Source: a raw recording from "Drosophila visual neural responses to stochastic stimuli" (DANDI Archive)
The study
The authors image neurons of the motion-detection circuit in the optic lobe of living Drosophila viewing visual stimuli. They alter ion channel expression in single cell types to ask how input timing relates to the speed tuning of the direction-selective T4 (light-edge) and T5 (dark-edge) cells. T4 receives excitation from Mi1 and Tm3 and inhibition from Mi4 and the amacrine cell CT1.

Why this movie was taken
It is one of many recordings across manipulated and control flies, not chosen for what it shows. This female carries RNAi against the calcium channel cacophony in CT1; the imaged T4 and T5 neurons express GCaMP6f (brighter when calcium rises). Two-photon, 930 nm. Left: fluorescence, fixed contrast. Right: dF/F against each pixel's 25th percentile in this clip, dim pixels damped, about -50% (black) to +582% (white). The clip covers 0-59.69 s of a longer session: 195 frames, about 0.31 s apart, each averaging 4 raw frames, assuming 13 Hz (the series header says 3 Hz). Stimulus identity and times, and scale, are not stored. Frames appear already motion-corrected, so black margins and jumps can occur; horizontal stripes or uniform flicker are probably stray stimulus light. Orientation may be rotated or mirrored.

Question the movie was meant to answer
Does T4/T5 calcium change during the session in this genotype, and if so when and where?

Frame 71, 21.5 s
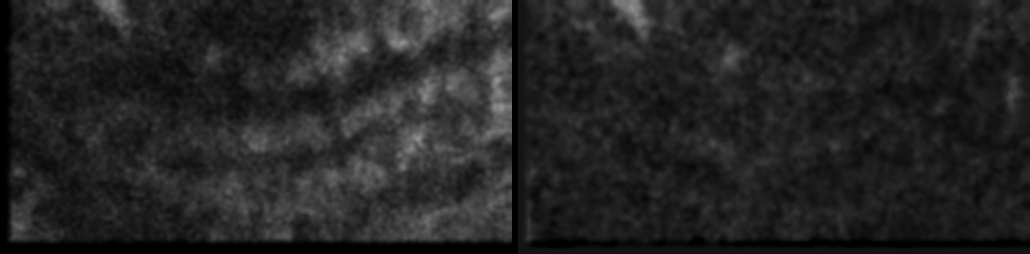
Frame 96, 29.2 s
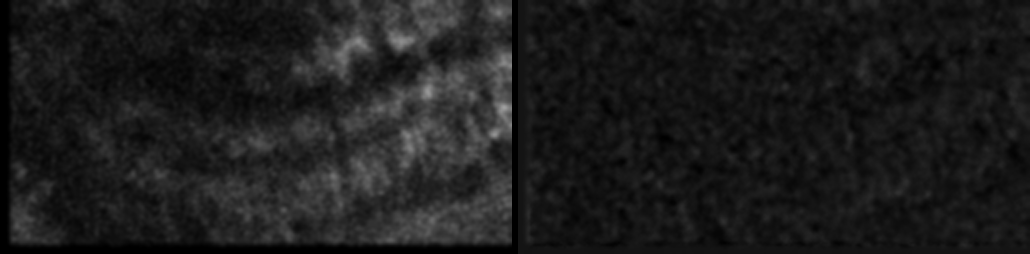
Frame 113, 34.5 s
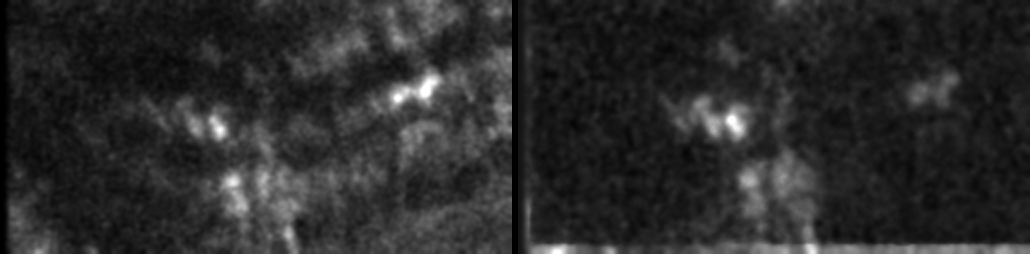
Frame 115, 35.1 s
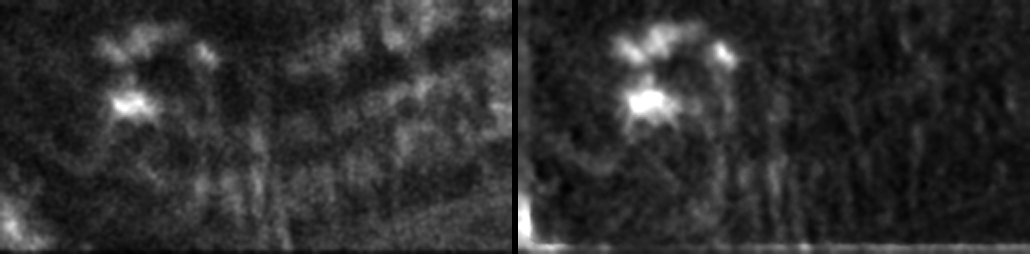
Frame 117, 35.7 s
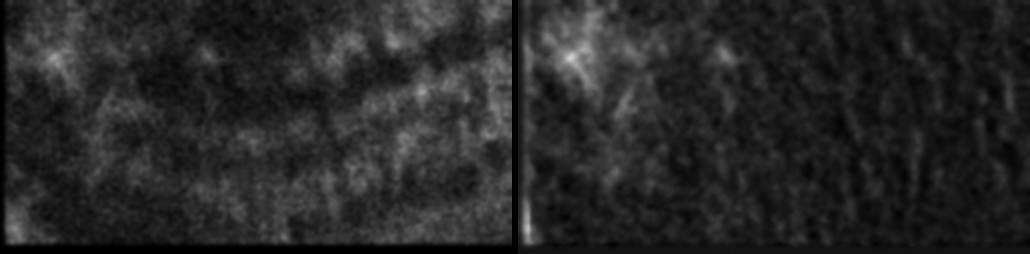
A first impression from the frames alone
Two activity states alternate every few seconds, in step with two brain positions. Seen: at 36.9, 40.9, 44.3 and 47.1 s the frames share one displacement (blank margin above). The lower clump and knob are active in the first three, and the upper-band spot in the last three. At 38.2, 42.5 and 45.8 s the displacement is opposite (blank margin below) and the edge patch is active. The first series alternates in a similar way, with the patch at 21.5-22.2 s and the knob and clump at 18.5 and 20.3 s. Similar displacements at 27.1 and 32.3 s leave the patch dark, so movement is not sufficient to make it appear. Known: Drosophila has muscles that move the retina, and moving an eye past fixed contrast shifts the image on it. Inference: movements of the fly, possibly of the retina, could displace the brain and sweep static edges back and forth across receptive fields. Cells with opposite preferred directions would then respond in turn. This could explain why activity between the shared stimulus times is stronger in this fly. Simpler options are a periodic stimulus that also makes the fly move, or focal shifts added to real responses.

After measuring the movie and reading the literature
Nerve-cell glow alternates with small brain movements
In one fly, two groups of glowing nerve-cell parts took turns brightening about every three seconds in step with small brain movements, and the recording cannot say whether the movement drove the cells or only carried already-active fibres in and out of the microscope's view.

First, what cannot be tested: depth, eye position, stimulus and raw-rate timing were not available, so the cause of this alternation is open. The source paper could not be read.

Seen: T4 and T5 neurons signal moving edges. After strong responses near 12 and 34 s shared by all six flies, small bright structures in this fly recur for about ten seconds, in step with a brain displacement that repeats every 3.1 s. The lower clump and the knob are each brighter at the upward-margin extreme in 7 of 8 cycles, and the edge patch at the opposite extreme in 8 of 8. Pixels chosen in one active window keep their sign on average in the other. The patch is dim while fully in the field, so cropping is not the reason. But this is not a switch of the whole field: 36% of the most variable pixels follow displacement strongly, the upper-band spot joins only in the second window, and both groups are sometimes bright together.

Untested: why. I lean, at about 55%, to sampling: movement changes which already-active neurites lie in the imaging plane. Brightness follows position with little lag. Swings of similar size in dark periods evoke nothing in these structures. Even there, the aligned image changes reproducibly with displacement (r = 0.28, above 13 of 13 shifted controls, though the highest control is 0.26).

Several results count against certainty. In the active pixels themselves, the dark-period image change hardly predicts the blinking (r = 0.06-0.16, two of four comparisons within controls). My first test, position against velocity, looked decisive at zero lag. Allowing one frame of lag, velocity fits almost as well: 0.74 against 0.80 for the clump, 0.72 against 0.78 for the patch, 0.58 against 0.73 for the knob. So the first reader's proposal, that eye movement sweeps edges across receptive fields, is less favoured but not refuted (about 20%). A mixture is about 18%.

The alternation is strong in 1 of 6 flies. The other five have at most 3% of variable pixels above |r| = 0.5 and no comparable rhythm. That argues against a shared periodic stimulus, and supports no claim about the genotype.

The processing could have produced it: motion correction removes lateral shifts only, and four-frame averaging hides short lags. The nearest opened paper, PMC7318612, shows opposite-sign signals from axial movement in mouse imaging. PMC10103069 shows that retinal movement activates fly visual neurons. Either cause is of a known kind; what is left is one unexplained example and a caution that second-scale timing in this clip is tied to movement.

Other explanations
Eye or head movement sweeping contrast over receptive fields, about 20%. FOR: Drosophila retinal muscles move receptive fields and evoke direction-selective responses (PMC10103069); dark-period silence also fits if no contrast is on screen; rectified velocity with a 0.3-0.6 s decay and one frame (0.31 s) of lag fits nearly as well as position: clump 0.74 against 0.80, patch 0.72 against 0.78, knob 0.58 against 0.73. AGAINST: fits less well in all three, using two fitted parameters; at zero lag with 0.3 s decay only -0.47 to 0.36 by window. The retina was not filmed, so brain displacement is only a proxy.
Mixture of sampling and real movement-linked activity, about 18%. FOR: sub-frame but non-zero lags. AGAINST: nothing requires it.
Periodic stimulus also moving the fly, about 6%. FOR: all six flies share response times near 12, 24-25, 34 and 46-47 s. AGAINST: 0 of 5 others show the 3 s alternation; V keeps cycling through dark periods. Stimulus log not stored.
Cropping or vignetting alone, about 1%. AGAINST: interior structures change two- to threefold with opposite signs.

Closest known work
PMC7318612 (passages read), nearest: z-movement in head-fixed mouse two-photon movies; running dimmed one synaptic ROI and brightened another, and correction changed the apparent correlation with locomotion. Same: movement-locked, opposite-sign signals after lateral correction. Differs: mouse, depth measured.
PMC10103069 (passages read): Drosophila retinal movements shift receptive fields and activate HS/VS cells. Differs: eye tracked, voltage; no T4/T5 calcium or 3 s alternation in the passages read.
PMC12214772 (passages read): brain motion alters fluorescence in Drosophila larvae; red-channel control. Differs: freely moving larva.
PMC12488493, PMC9651947: titles and openings only, not opened.
Left as new: one adult fly with rhythmic, opposite-sign T4/T5 modulation locked to displacement, cause unresolved.

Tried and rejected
Patch cropping: rejected.
Velocity versus position as a decisive test: withdrawn. Without lag it favoured position; with lag the gap is small.
Resting map as proof of a focal cause: withdrawn for the active pixels.
Registration residual: rigid residuals reach 2.5 and 5.4 px in the second window; maps keep some correlation after rigid and flow alignment, but imperfect warp correction is not excluded.
Horizontal displacement as driver: weaker (mean |r| 0.22 against null 0.14).
ROI resting brightness against V in dark periods: inconclusive. Knob relative variation is 7-13% there and r changes sign between periods (+0.22, -0.45); the patch keeps a weak same-sign relation (-0.29, -0.56).
CT1-RNAi and between-edge activity, as fraction of edge response: 0.50, 0.25, 0.29 in three CT1-RNAi flies; 0.15, 0.15, 0.08 in the other three. Unmatched fields, movement-inflated; no genotype claim.
Could processing produce it? Averaging of 4 raw frames hides lags under 0.31 s and blurs fast shifts; motion correction removes lateral shift only, so depth or warp changes remain; small margins read as zero. Traces used the fluorescence panel, not dF/F. The 60 s excerpt is 780 of 12762 raw frames and offers two active windows.

